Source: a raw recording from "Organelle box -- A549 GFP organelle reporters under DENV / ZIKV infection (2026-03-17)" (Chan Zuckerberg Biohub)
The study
Live A549 human lung adenocarcinoma cells, each well carrying one GFP-tagged organelle marker, were imaged in 3D every 6 h on a spinning-disk confocal in two uninfected wells, one condition with Dengue virus and one with Zika virus.

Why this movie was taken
It is one of 17 uninfected control fields with this marker (wells A4 and B4; this one is B4), for comparison with nine Dengue fields (well C4). It was not selected for any event and may be uneventful. Left: GFP-tagged SLC3A2, a plasma membrane marker, as a maximum projection that may not span the full cell depth. Right: label-free phase reconstructed from brightfield, one plane. No virus was added and no channel reports infection. Five frames at 0, 6, 12, 18 and 24 h after the first frame; 0.353 µm per pixel. GFP is reduced in size, shown at gamma 0.7 with fixed contrast, and its brightest parts can saturate. Bleaching, drift and focus are uncorrected. Cells can move, divide or detach unseen between frames. Fields of one well may overlap.

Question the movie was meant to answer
How do the plasma membrane marker, cell shape and cell coverage look over 24 h without virus, as a baseline for infected wells?

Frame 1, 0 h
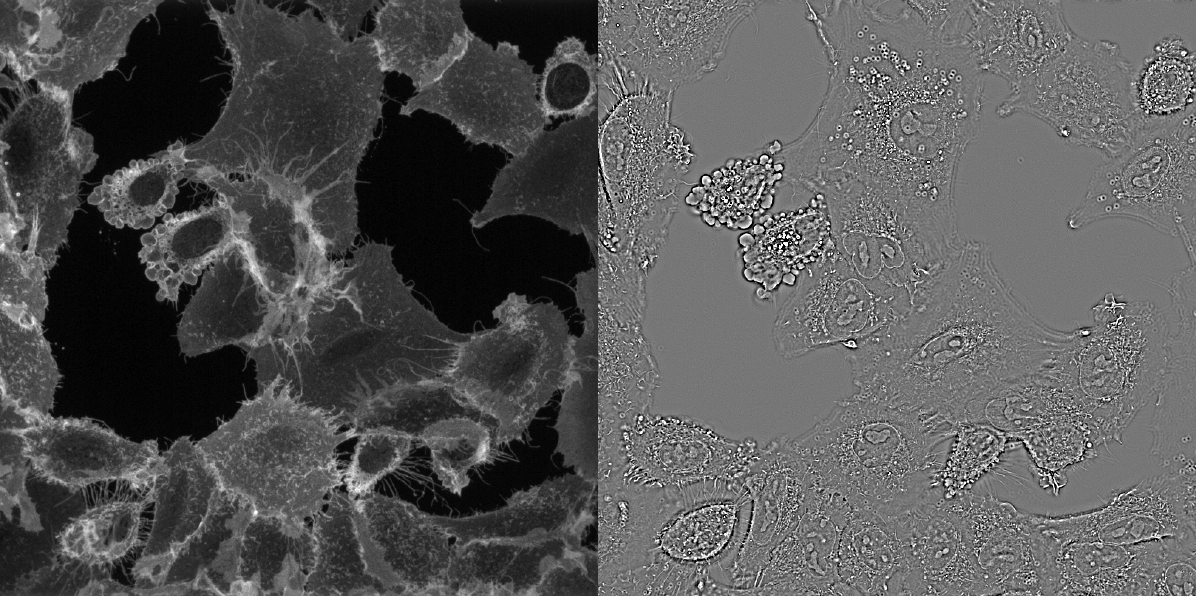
These A549 cells, an epithelial line from a lung adenocarcinoma, form a living but incomplete sheet, and GFP-SLC3A2 outlines their surface. SLC3A2 (CD98 heavy chain) is a single-pass glycoprotein known to carry amino acid transporters such as LAT1 and xCT to the plasma membrane and to bind integrin β subunits, so it links nutrient uptake to adhesion. The marker fills broad lamellae evenly and brightens where membrane is folded or stacked: microvilli, filopodia, and the margins where neighbours overlap. The nuclei exclude it.

Most cells are flat and well attached, with clear nuclei and nucleoli in phase, and cell-free gaps leave room to spread or divide. A few are compact, with retraction fibres still anchoring them to the substrate; one pair low in the field is joined by a narrow strand and may be recent sisters.

Two adjacent, similar-sized cells at the central gap are covered in membrane-bounded blebs, where cortical actin has probably let go of the membrane under pressure. They could be daughters respreading after division or cells entering apoptosis; one frame cannot decide, but respreading or fragmentation by 6 h would.

With no virus added, the series will show how much blebbing, rounding and coverage change is ordinary before Dengue wells are judged.

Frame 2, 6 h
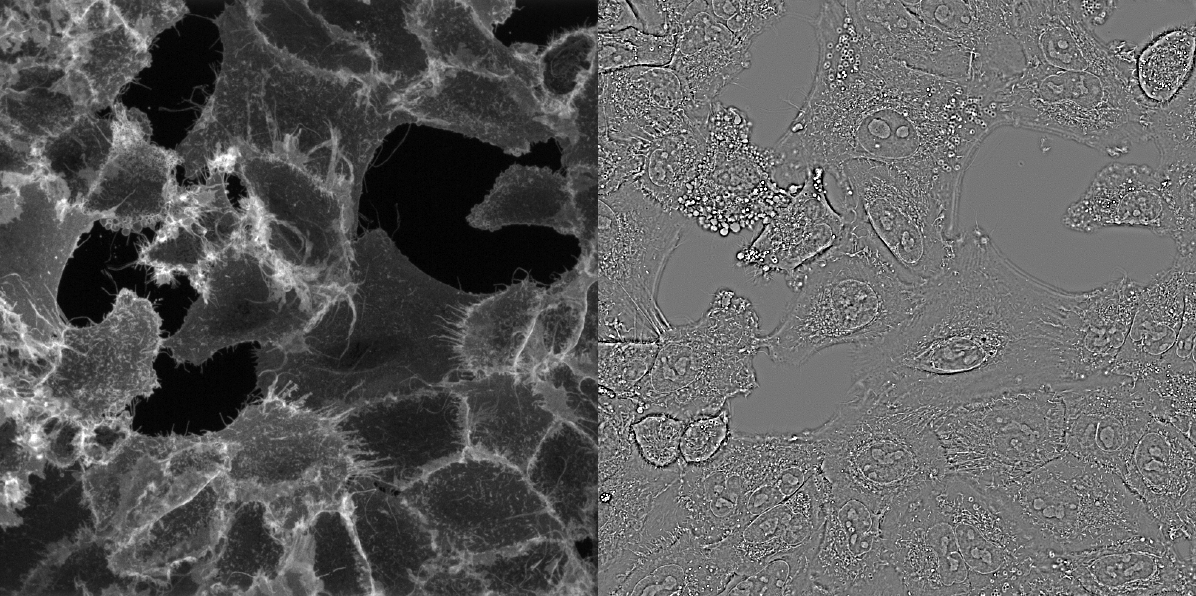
The sheet is closing because more cells now share the substrate: bare area has halved, from about 23% to 12%, while nuclei in view have risen from about 30 to about 40, so the mean footprint per cell has shrunk. Cells have advanced into the central gap from the left, split it into smaller openings, and filled the lower-right gap. Broad lamellae line some of these openings, and SLC3A2 now marks continuous borders between lower-right neighbours, where apposed or overlapping membranes add signal. Division and entry of cells from outside the field must both be considered; individual cells still spread locally.

The two blebbing cells have not visibly broken up. If the cells now at that site are the same two, the upper has flattened into a polygon with blebs mainly along its free edge, while the lower is still small and carries spiky protrusions. Flattening argues against rapid apoptosis and suggests partial reattachment of the actin cortex. Blebs that last this long do not suit simple post-division respreading, which in another epithelial line is mostly finished about 20 min after anaphase onset (PMC7614879); chronic blebbing from weak cortex attachment or stress is at least as likely.

The narrow-bridged pair is no longer recognisable among flat cells, which fits daughters respreading. A new pair of compact, abutting cells at lower left looks like recent sisters, though no division was caught.

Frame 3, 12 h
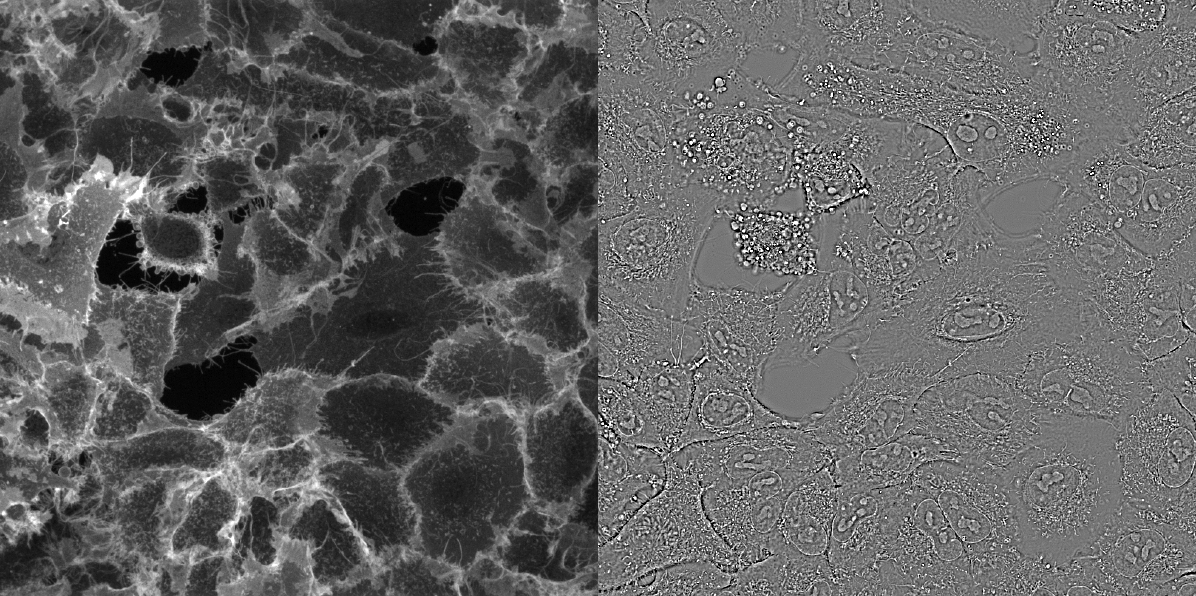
The sheet is now nearly confluent, with under 3% of the substrate bare, and more cells are sharing it: nuclei in view number in the mid-forties, against about 40 at 6 h. Migration contributes visibly. A large cell with two round nucleoli appears to have moved about 30 µm toward the largest 6 h gap, which neighbours have reduced to a small oval of roughly a tenth of its former area. SLC3A2 outlines fine filopodia or retraction fibres reaching into the remaining openings, and ruffled, overlapping margins brighten where cells crowd on the left. The compact lower-left pair is no longer distinct among flat cells, again consistent with sisters respreading.

Division is also under way. A still-flat cell near the lower-left corner has lost the smooth nuclear outline and nucleoli its neighbours show and holds a cluster of short rods instead, most simply condensed chromosomes at mitotic entry.

Blebbing persists at the central-left site. A small cell there has a rim of SLC3A2-lined blebs and dense refractile bodies in phase; another compact cell lies beside it and a flatter one with scattered vesicles above. Which of these are the original pair cannot be traced across 6 h. Chronic blebbing, stress or slow death all remain possible, and local blebbing belongs to the uninfected baseline.

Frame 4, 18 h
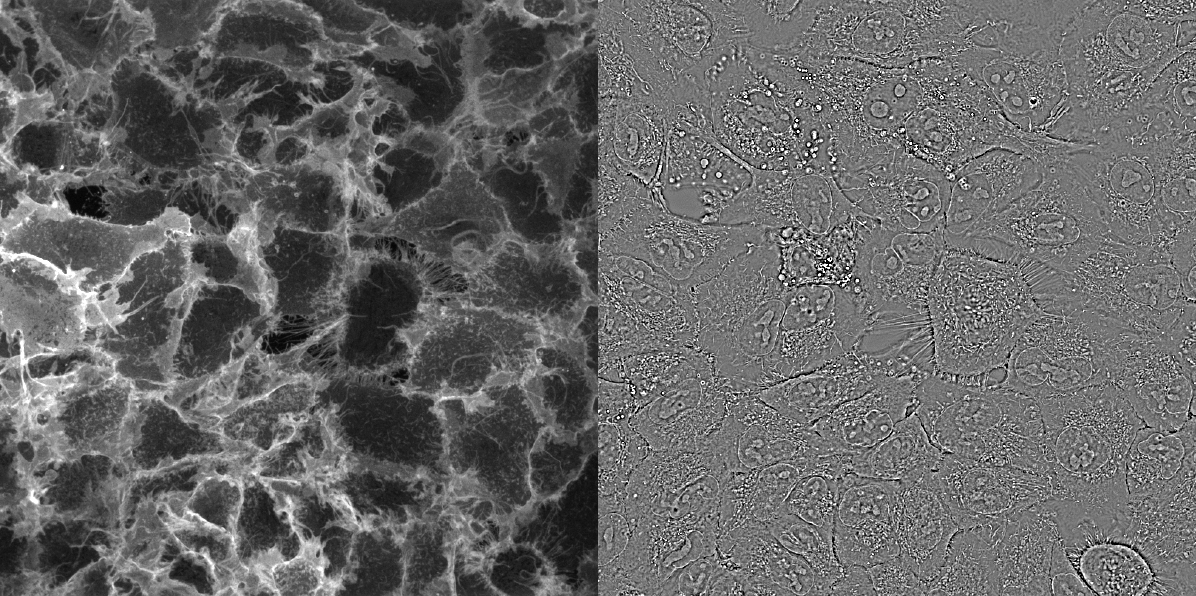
The sheet has closed over almost all its openings: lamellae now cover most of the gap around the blebbing cell and the large one below it, leaving one small opening near a vesicle-filled cell. SLC3A2-bright margins overlap across this region. About 50 nuclei are now in view, so closure reflects added cells as well as crawling; the mean footprint per cell keeps shrinking.

Closure is not one-way. Where a broad, flat cell with a clear nucleus lay at the centre, a smaller cell now stands with dense parallel SLC3A2-positive fibres on both sides, crossing newly exposed substrate. If it is the same cell, it has pulled in its edges while its adhesions held, leaving retraction fibres. Early mitotic rounding is the best reading: the nuclear outline and nucleoli are gone, and a central cluster of short dense rods, probably condensed chromosomes, has replaced them. Interphase cells losing adhesion can also round on retraction fibres (PMC10165398), but would keep their nucleus. A rounded cell at the lower-right edge is similarly tethered, with a central dense clump and no clear nucleus, and is probably mitotic too.

A small cell near the old blebbing site is still packed with refractile bodies but no longer shows a clear SLC3A2-lined bleb rim and sits among overlapping neighbours. If it is the 12 h cell, cortex and membrane have probably re-engaged, which weakens the slow-death reading without excluding stress.

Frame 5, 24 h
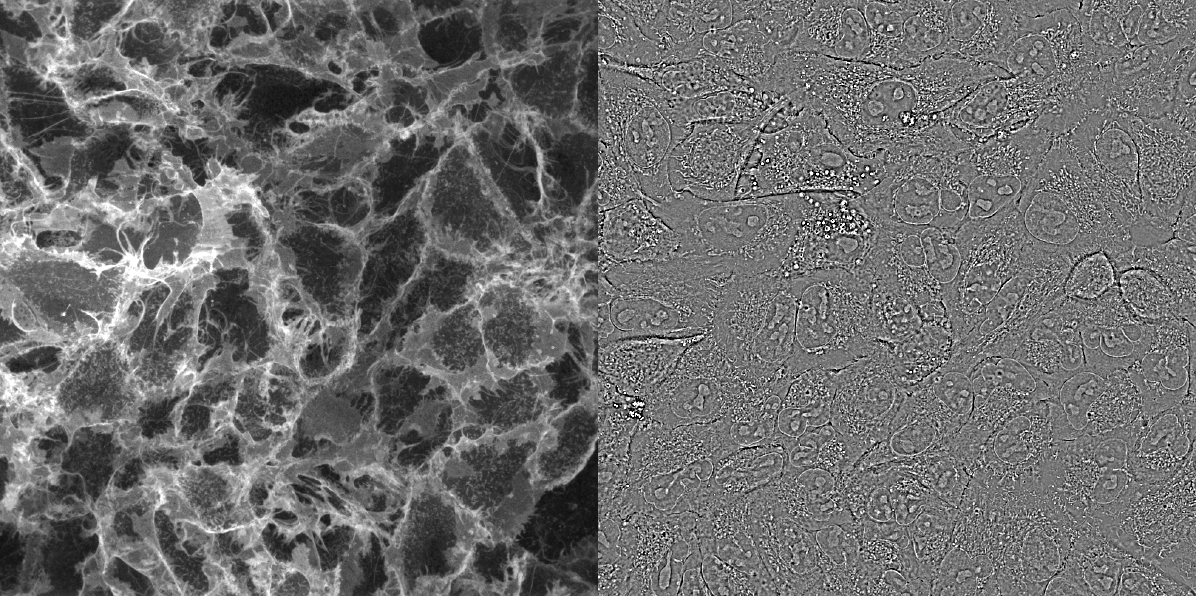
The sheet is now confluent, and crowding more than gap filling remodels the surface: about 70 nuclei are in view, against about 30 at 0 h, so each cell has on average little more than half its first footprint. Division alone would need more than one round in 24 h, so some cells probably also moved in.

Flat cells cover the substrate where the central cell had drawn in, and its dense fibres are gone. Two flat cells with adjacent nuclei lie near its old position and may be its daughters, respread after mitosis, but 6 h hides the link. The tethered lower-right cell is likewise no longer distinct, so these retractions look local and transient.

SLC3A2 signal has risen across the field, mostly in a widening network of borders, while the dimmest cell areas have changed little. On the left it brightens along thick ruffles and a finely striated, fan-shaped lamella, most simply because membranes fold and overlap, though more marker at the surface cannot be excluded. A cell packed with refractile bodies persists beside this fan with a visible nucleus and no fragmentation. If it is the earlier one, slow death becomes less likely, but stress does not.

A compact, abutting pair at the right is probably recent sisters, suggesting that division continues. Uninfected baseline therefore includes mitotic rounding, blebbing, refractile bodies and brighter margins; none alone would indicate Dengue.

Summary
A549 cells build an epithelial sheet by crawling and dividing until neighbours limit them. GFP-SLC3A2 outlines this remodelling; the native protein is known to support amino acid transporters and bind integrins, but neither function is measured here. At 0 h about 23% of the substrate was bare, and flat cells coexisted with compact, tethered and blebbing ones. Bare area fell to about 12% at 6 h, under 3% at 12 h and almost none by 18 h. Nuclei in view rose from about 30 to about 70 over 24 h, so the mean footprint per cell nearly halved: added cells, not wider spreading, account for most of the closure. At 12 h one flat cell, and at 18 h two cells drawn in or rounded on retraction fibres, held rod-like or clumped bodies in place of a nucleus, most simply mitotic chromosomes; the substrate exposed at 18 h was covered again by 24 h. As cells crowded, SLC3A2 brightened field-wide, mainly at ruffled and overlapping margins and most strongly on the left. Compact pairs at 0, 6 and 24 h also suggest division. With 6 h gaps, division and entry from outside the field cannot be separated.

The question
The movie answers this partly. Without virus, SLC3A2 stays on lamellae, protrusions and cell margins throughout. Its pattern shifts from broad, even lamellae with free edges (0 h) to a dense network of bright, overlapping borders (18 and 24 h), and its mean signal over covered substrate rises by about 60%. Most cells remain flat with clear nuclei and nucleoli; a few bleb (0 to 12 h), round up on retraction fibres (0 and 18 h) or sit as compact pairs. Coverage rises from patchy to confluent, with no visible net loss of the sheet. One field cannot give the variability of these behaviours: two other uninfected fields started about 40% bare and were still about 4% and 19% bare at 24 h, and marker signal rose only about 8% in the less crowded one. Projected brightness is not surface amount. Dengue fields should be compared at matched time and density.

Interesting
1. Cells packed with refractile bodies recur near the same site from 0 to 24 h, blebbing until 12 h, without visible break-up. This could be chronic stress, or storage of lipid or lysosomal material. Confidence in persistence is moderate, since identity is untracked; in cause, low. Annexin V, lipid and lysosome dyes, with imaging every few minutes, would test it.

2. Some left-hand cells show brighter SLC3A2 even across broad lamellae at 12 and 18 h, while the large central cell stays dim at 12 h. Expression or surface delivery may differ between cells, or thickness and overlap may explain it. The difference is clear; its cause is uncertain. Normalising to a uniform membrane dye in the 3D stack would separate these.

3. The central cell at 18 h stands between unusually dense, parallel SLC3A2-positive fibres, with a cluster of dense rods where its nucleus should be. This is probably early mitotic rounding, in which retraction fibres keep the footprint that daughters later reoccupy (PMC7614879). Confidence in retraction is high; in mitosis, fairly high from shape alone. A chromatin marker with imaging every few minutes would confirm it and show whether the two flat cells near that site at 24 h are its daughters.

